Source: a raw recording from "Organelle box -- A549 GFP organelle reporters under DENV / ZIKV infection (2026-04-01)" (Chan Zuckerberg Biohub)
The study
Live human A549 lung adenocarcinoma cells, each well carrying one GFP-tagged organelle marker (SEC61B, TOMM20, EEA1 or CLTA), are imaged every 6 h on a spinning-disk confocal, uninfected or after dengue or Zika virus is added.

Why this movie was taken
It is one of 17 dengue fields with the TOMM20 marker (wells B3, B4), alongside 16 Zika and 6 uninfected fields, collected to compare organelles across conditions. It was not chosen for any event and may be uneventful. This field is from dengue well B4. Left: TOMM20-GFP (mitochondrial outer membrane), maximum projection that may not span the whole cell depth, gamma 0.7, fixed contrast; the brightest parts can saturate. Right: label-free phase, one plane. Scale 0.352 µm per pixel (each panel about 210 µm wide). Four frames, at 0, 6, 12 and 18 h after the first; filming began a few hours after virus was added, exact delay and dose not given. No channel shows which cells are infected. Cells can move, divide or detach unseen between frames. No correction for bleaching, drift or focus. Fields of one well may overlap and are not independent replicates.

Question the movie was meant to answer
Do the mitochondrial network (shape, distribution, brightness) and the cells' number, shape and position change over 18 h in a dengue-virus-treated well, and if so, how?

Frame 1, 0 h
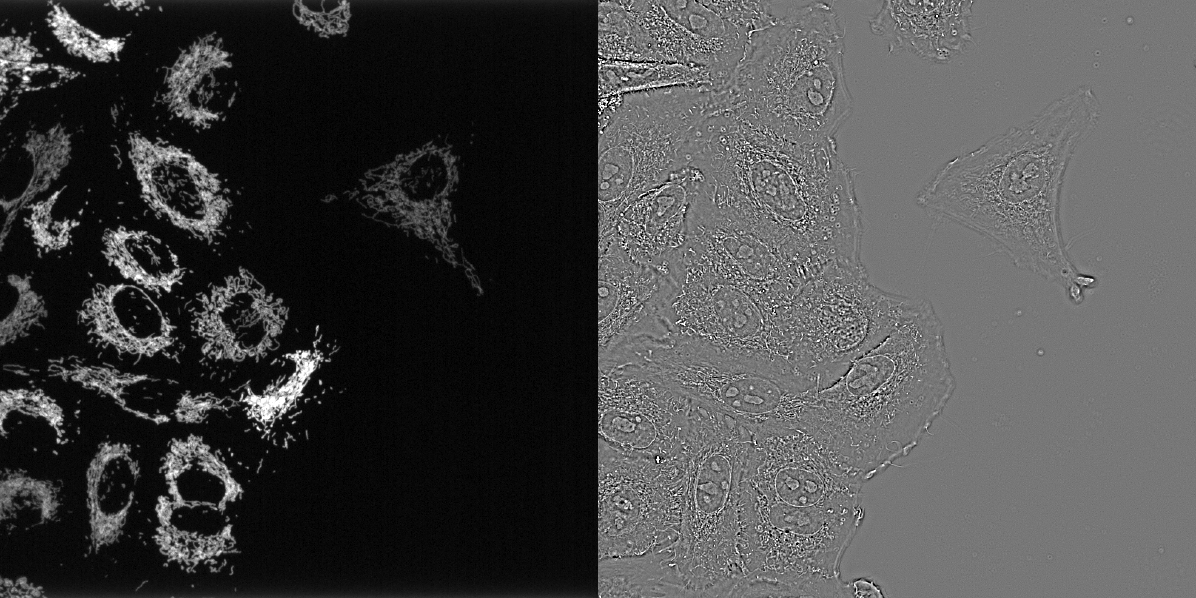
These A549 cells form an epithelial sheet with a free edge, and one spread, triangular cell sits alone on the open substrate. TOMM20, a receptor of the outer-membrane protein import complex, outlines mitochondria, which microtubule motors position and which fusion and fission keep remodelling. Dengue copies its RNA on ER membranes that touch mitochondria. Other studies report both elongation, through reduced DRP1-driven fission, and fragmentation, through mitofusin cleavage, so the movie asks which change, if any, appears here.

At this point, a few hours after virus addition, the cells look healthy: they are flat and adherent, with distinct nuclei and nucleoli, and broad thin lamellae at the sheet margin. Most mitochondria crowd around the nucleus as rings or crescents of intertwined tubules, with short separate pieces farther out, leaving the lamellae nearly empty. The lone cell instead extends long, dim tubules into one of its corners. One edge cell packs its mitochondria into a very bright crescent beside its nucleus, surrounded by short fragments; saturation hides its inner structure. Brightness differs between neighbours, probably mostly through tagged-protein level and mitochondrial crowding. Without an infection marker, this variety cannot be assigned to dengue and serves as the starting point rather than a true pre-infection baseline.

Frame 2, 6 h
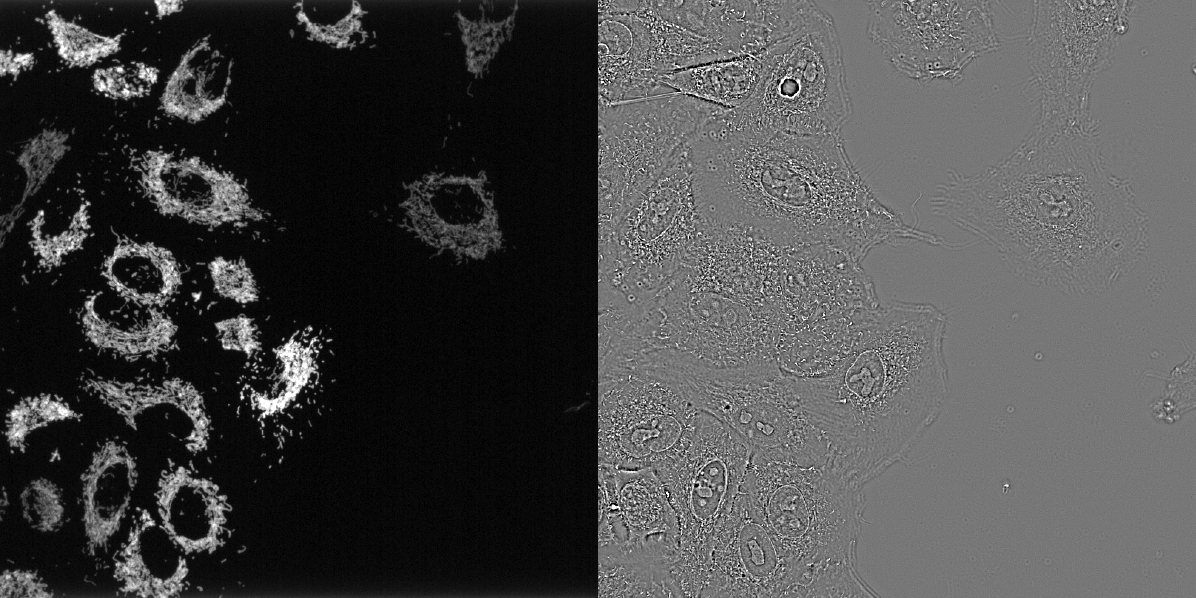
The cells keep rearranging and moving, and most mitochondrial networks are reshaped rather than lost. The isolated cell has given up its triangular shape and long tail: it is broader, its extended tubules are gone, and TOMM20 now rings the nucleus, probably because microtubule transport followed the change in cell polarity. A newcomer touches it, and a sheet-edge cell points a tapered protrusion toward it. Within the sheet, an elongated cell's mitochondria, formerly at both ends of its nucleus, now arch around one side.

Where one cell had a wide ring, two compact, facing clusters of similar brightness lie apart, suggesting an unseen division that shared mitochondria between daughters; arrival of another cell is less likely. The bright edge cell keeps its crescent, with many short pieces around it. One upper cell shows lumpy, rounded mitochondria, and its neighbour has a large refractile body, perhaps a vacuole or engulfed debris. Neither shows infection, and no fragmentation or elongation is shared across cells.

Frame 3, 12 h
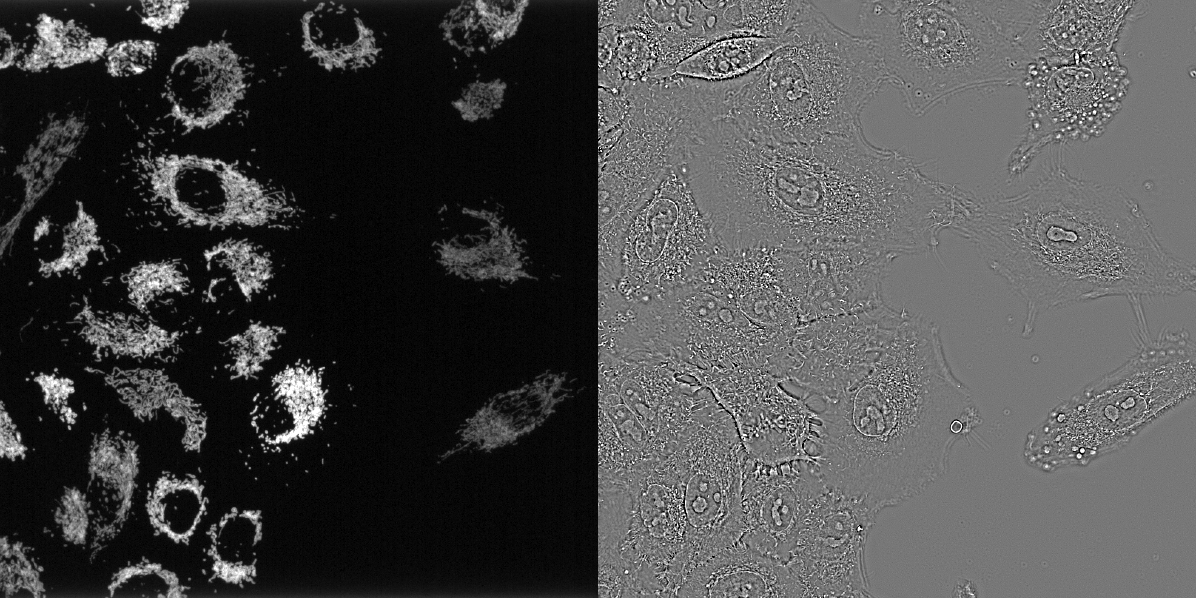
The cells keep migrating and making contact, and each network follows its own cell's shape. The two facing clusters have opened into broader, looser networks, as expected of daughters respreading after division, which strengthens that earlier inference. Neighbouring rings have become one-sided caps, and the arched network has spread into clearly separate long tubules. By contrast, the bright edge cell has a wider crescent of short, rounded pieces with fewer scattered fragments, although saturation and projection limit that comparison.

The isolated cell's ring is now an uneven crescent, while its thin processes meet the sheet edge and an arriving elongated cell, whose mitochondria align along its axis. A contracted cell nearby is covered in rounded surface bodies and holds a small, dim TOMM20 cluster beside an intact-looking nucleus. The arriving cell carries similar bodies at one end yet has a well-spread tubular network, and some cells in uninfected wells bear them too, so they do not by themselves mean death or infection; blebbing from respreading, retraction or stress are all possible. The large refractile body is gone and its host looks healthy, with a fuller ring; the body may have been cleared, expelled or lifted out of the single phase plane. Mitochondrial shapes still diverge between cells, giving no field-wide response attributable to dengue.

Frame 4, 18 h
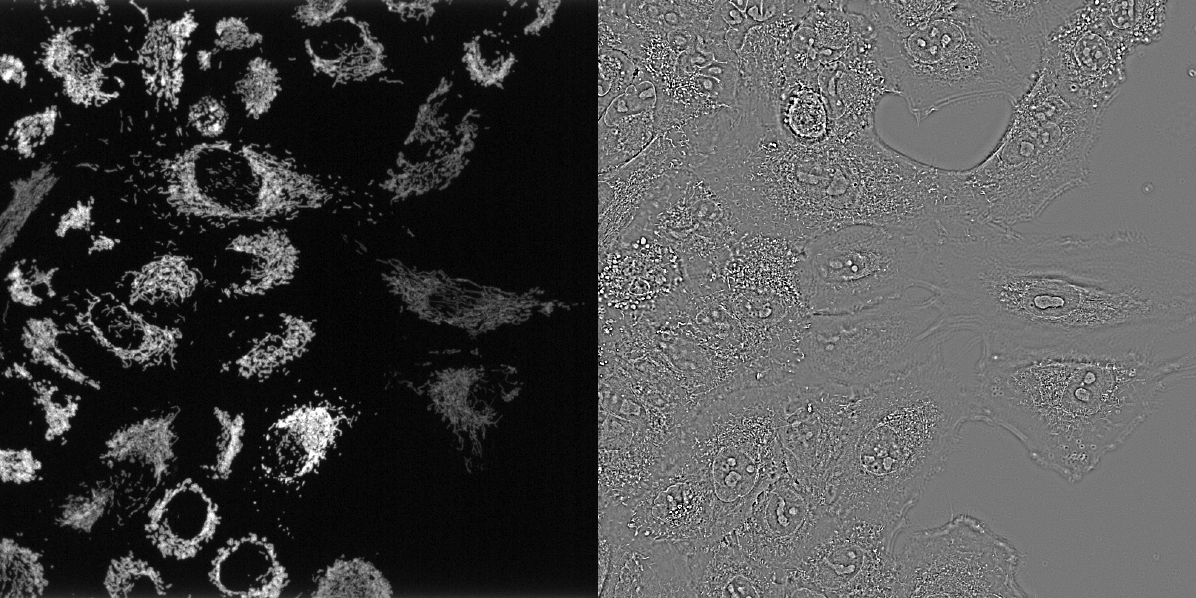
The sheet keeps advancing, and at least one more of its cells has apparently divided. Where the former host of the refractile body had one wide mitochondrial ring, two smaller nuclei now lie close together, each with a compact TOMM20 cluster on its far side. The clusters hold nearly equal signal that together matches the old ring, as expected when a mother shares mitochondria between daughters, although the division itself fell between frames. Beside them sits a rounded cell with compact, lumpy mitochondria; it could be the contracted, spindle-shaped neighbour rounding up for division, or a dying cell.

The formerly isolated cell, recognisable by its dumbbell-shaped nucleolus, has become long and narrow; its mitochondria now run as parallel tubules along that axis, probably on realigned microtubules. The elongated newcomer has broadened and lost most of its surface bodies, so for that cell they were reversible. A loose network occupies the contracted cell's former area, but it surrounds what look like two nuclei and carries nearly three times the earlier signal, so that cell's recovery is not established. Several sheet cells show open networks of clear tubules, while the bright edge cell keeps its crescent and short pieces. Two sheet cells look coarsely granular in phase: one had been growing more granular since earlier frames and keeps a tubular network; the other lies where there was little TOMM20 before, so it may have moved in. Neither collapse nor shared fragmentation appeared, and without an infection marker a dengue effect remains undetermined.

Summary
TOMM20 sits in the mitochondrial outer membrane, so its signal shows where microtubule motors place mitochondria and how fusion and fission shape them. At 0 h, most A549 cells in the sheet held perinuclear rings or crescents of tubules, leaving their lamellae nearly empty, while a lone cell extended tubules into one corner. By 6 h that cell had lost its tail and ringed its nucleus with mitochondria. Two compact, facing networks replaced one ring in the sheet and together carried the same TOMM20 signal (within about 2%), so an unseen division is likely. By 12 h these had loosened, as expected of respreading daughters, and migrating cells were making contact. A contracted cell covered in rounded surface bodies had a small, dim network. By 18 h a second ring had been replaced by two nuclei with near-equal clusters, again summing to the earlier signal and probably another division. The formerly lone cell was elongated, with parallel mitochondria. The sheet and incoming cells had closed much of the open space. Throughout, networks mostly followed cell shape and polarity, probably through microtubule reorganisation.

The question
Partly answered. Cell number in view, shape and position clearly change: countable networks rise from roughly 20 to about 35, through arrival and probably at least two divisions, and cells cover about 54% of the field at 0 h and 77% at 18 h (thin lamellae partly missed). Two uninfected fields from one other well fill in similarly (71 to 89% and 63 to 84%), so this growth needs no dengue explanation. Mitochondrial distribution changes cell by cell, most clearly in the lone cell across all four frames. Shape shows no shared direction: long tubules, short pieces and rings coexist at 0 and 18 h. Mean TOMM20 brightness within mitochondria stays within about 5% across the four times and close to the uninfected fields; saturation, projection and possible bleaching limit finer comparison. Whether dengue causes any of the cell-level changes is not answered, because infected cells are unidentified, there is no pre-infection frame, and two uninfected fields cannot exclude a small or late effect. In A549, dengue's cleavage of mitofusins and impaired fusion were reported around 24 h or later at high dose [PMC4696832], so the film may also end early.

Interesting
1. The edge cell keeps a very bright crescent and short mitochondria at all four times. High TOMM20-GFP expression might alter its network, or its mitochondria may simply be dense. The persistence is fairly certain, its cause is not. Unsaturated imaging with an independent mitochondrial dye, across cells of different GFP level, would separate these.

2. The lone cell keeps a dim network, its summed TOMM20 signal staying within about 10% from 0 to 18 h even after it joins its neighbours, and several incoming cells are equally dim. One cell that began outside the sheet is nearly as bright as sheet cells, and one sheet cell is dim. This favours a lasting difference between cells in expression or mitochondrial content over an effect of contact, with modest confidence because few cells are involved. Tracking lineages and measuring total TOMM20-GFP per cell through full z-stacks would test it.

3. At 18 h two neighbouring sheet cells look coarsely granular in phase. One became so gradually over the film while keeping tubular mitochondria; the other may have moved in. Vesicle or lipid accumulation, stress or infection could explain this, but vesicle-rich cells also occur in the uninfected wells, so the look is not specific. Dengue NS3 or dsRNA staining with lipid-droplet and lysosome dyes, compared with uninfected wells, would distinguish them.

